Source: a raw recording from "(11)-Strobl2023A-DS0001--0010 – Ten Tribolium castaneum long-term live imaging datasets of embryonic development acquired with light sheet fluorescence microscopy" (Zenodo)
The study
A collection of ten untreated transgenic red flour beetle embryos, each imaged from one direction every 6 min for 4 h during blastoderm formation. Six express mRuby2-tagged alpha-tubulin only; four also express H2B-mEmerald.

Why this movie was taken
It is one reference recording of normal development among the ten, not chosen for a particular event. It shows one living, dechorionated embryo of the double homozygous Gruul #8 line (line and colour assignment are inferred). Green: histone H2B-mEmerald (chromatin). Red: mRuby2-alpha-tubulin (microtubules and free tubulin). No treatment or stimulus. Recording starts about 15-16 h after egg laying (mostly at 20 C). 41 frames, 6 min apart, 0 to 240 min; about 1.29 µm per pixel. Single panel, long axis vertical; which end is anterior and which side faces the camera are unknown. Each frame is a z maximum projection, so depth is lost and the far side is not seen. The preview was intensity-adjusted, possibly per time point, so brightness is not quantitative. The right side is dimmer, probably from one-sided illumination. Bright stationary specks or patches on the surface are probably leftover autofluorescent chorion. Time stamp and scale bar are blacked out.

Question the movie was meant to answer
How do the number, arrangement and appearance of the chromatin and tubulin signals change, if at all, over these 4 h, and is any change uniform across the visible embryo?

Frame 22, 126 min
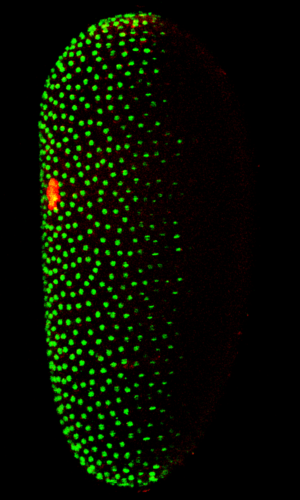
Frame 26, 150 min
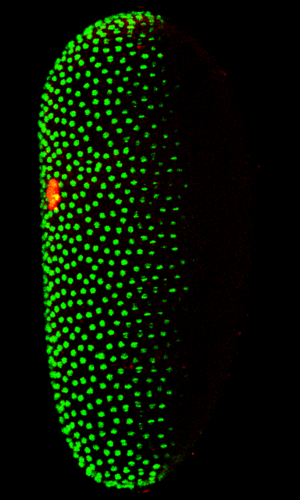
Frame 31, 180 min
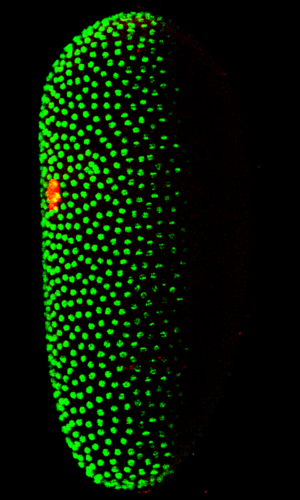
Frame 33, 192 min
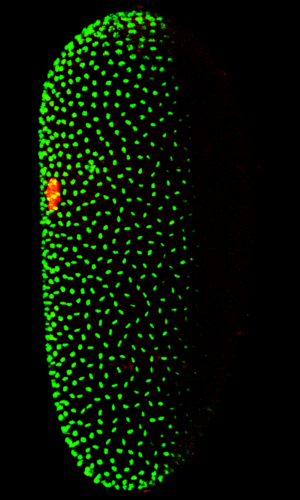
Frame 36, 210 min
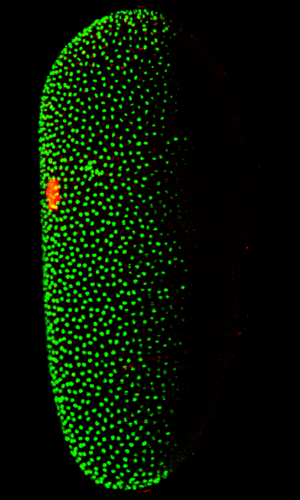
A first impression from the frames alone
Whole interphase nuclei gather into a persistent cluster that condenses in phase but does not resolve into clean sister pairs. Seen: nuclei at this site are separate at 120-132 min. Two touch by 144-150 min, and others join mainly after 162 min, giving a tight group by 174-180 min. At 192 min it condenses with its neighbours. At 198-204 min it is irregular and lacks clean paired sets, and by 210-216 min it has loosened into two groups. It is still crowded at 240 min while surrounding nuclei keep their spacing. Established: in insect syncytia, asters space nuclei, and defective nuclei may lose their centrosomes or sink from the surface. Inference: local loss of aster repulsion or damaged nuclei awaiting removal. Aggregation begins in interphase, at least 30 min before the third mitosis, so the third division cannot have started it. The intact mitotic phase separates a spacing defect from a timing defect. The notes report similar clumps in at least one sibling recording.

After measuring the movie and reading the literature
Neighbouring beetle nuclei clump together between divisions
In a living beetle embryo, five surface nuclei drifted together over about an hour between two divisions, condensed in time with their neighbours as an untidy clump and stayed crowded to the end; the same measurement finds one such gathering in one of three sibling recordings, the cause is untested, and light damage is a leading suspect.

Surface nuclei of a syncytial beetle embryo normally spread into an even array after each division and hold it until the next. What cannot be tested here comes first: depth, centrosomes, the effect of light dose, and the fate of the nuclei after 240 min. So the cause stays open.

What is seen is one event of five nuclei in DS0010. Separate at 114-132 min, they approached one another through interphase and touched by 174-180 min. Their group radius fell from 9.3 to 5.1 px while nearby groups stayed near 10 px, and their territory fell to 46% of controls. A blind scan of inward motion ranks this site first, at -3.27 px against -1.47 px for the next site; none of 76 fixed comparison centres comes close. Maximum projection and clipped contrast cannot create this sideways motion, though they may exaggerate the fused look.

Back-tracking suggests two sister pairs and one half of a third, after an ordinary-looking division. Neighbours moved in too, as they would if filling space or being pulled.

The clump condensed with its neighbours at 192-198 min. It then separated untidily, with some plate-like figures but not five clean pairs. At 240 min 12 peaks are resolvable, at the top of but inside the control range of 7-12, so the reader's "does not resolve" is too strong. Loss from the surface was not seen. Interphase tubulin near the members did not differ from controls, though it is faint, so loss of asters is unsupported rather than refuted.

By the same measurement the event repeats in 1 of 3 siblings: DS0007, again the top site of its scan. Some tests there are weak, and its group was not crowded at the start. A chain in DS0008 is visual only and not backed by the scan. DS0009 shows none.

The best reading is a local failure of spacing in interphase with timing intact. Light stress is a plain candidate: the authors needed 23 attempts for four surviving recordings and call early Tribolium disproportionately light-susceptible. The passages read do not mention clumps.

The nearest paper, PMC13197460, links crowding to clustered mitotic failure and loss of nuclei in heated fly embryos. In PMC5374399 fly nuclei collide at mitosis, never fusing in interphase. What is left as new is the interphase onset and retention, in two embryos. It is a modest case of a known kind, and a caution for users of these movies as a flawless reference.

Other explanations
1) Damaged or defective nuclei awaiting removal, as in fly nuclear fallout (0.2). For: two apparent sister pairs take part; two members look small; some chromatin has little tubulin. Against: the earlier division looks ordinary, condensation is on time, chromatin is still present at 240 min. Later sinking is untestable here.
2) Local cortical contraction or yolk-ward flow that drags nuclei (0.2, overlaps the main reading). For: neighbours at 15-28 px also move inward in DS0010. Against: passive filling of freed space predicts this too; not significant in DS0007.
3) Projection overlap at different depths (0.08). Cannot explain the sideways convergence, may explain the late fused appearance.
4) Saturated preview (0.03). Affects outlines and areas, not centre motion.
5) Effect of the nearby patch (0.04). It is 50 um or more away, nearer nuclei stay spaced, and the DS0007 site has no such patch.
6) Spontaneous rare spacing error unrelated to light: not separable from phototoxicity with these data.

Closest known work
Nearest, PMC13197460 (opened, passages): fly embryos at elevated temperature; crowding by Voronoi area precedes clustered mitotic failure and expulsion of nuclei. Same: local crowding before a cluster of poor divisions. Differs: regional crowding under heat, nuclei lost; here a handful of nuclei collapse towards contact in interphase and remain to the end of recording.
PMC5374399 (opened, passages): fly maternal-haploid mutants; chromosomes of neighbours collide at metaphase or anaphase, and the authors never saw interphase nuclei fuse. It also cites nuclear fusions in Centrosomin-deficient embryos with reduced spindle spacing. Differs: mitotic, mutant; here gathering starts in interphase, fusion not shown.
PMC8641897 (opened, passages): infers attractive internuclear forces in normal fly arrays plus short-range repulsion; evens density, no clumps in the passages read.
PMC9259616 (opened, passages): cricket nuclei move towards unoccupied space, opposite to the members.
Abstract only, not opened: PMC10153138 (spindle collisions and fallout), PMC10911390 (aster positioning).
Left as new: interphase onset and in-phase, retained clump, in two Tribolium embryos.

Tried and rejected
Blob-size detector: finds the site at most frames from f30, but too many false hits after the last division and at the curved edge for rates. Tightest-quintet ranking: dominated by edge foreshortening; "most crowded embryo-wide at birth" rejected, and the DS0007 group was not crowded at the start, so starting crowding is not a general precondition. Quartet scan: weak in DS0007, misses DS0008. Inflow scan: does not support DS0008, cycle-11 windows uninformative. Per-nucleus interphase tubulin: no difference, low signal. Automatic tracks of several members end at contact, so later positions were hand-placed. Integrated green as DNA content: rejected because of clipping. The 240-min peak count lies inside the control range.

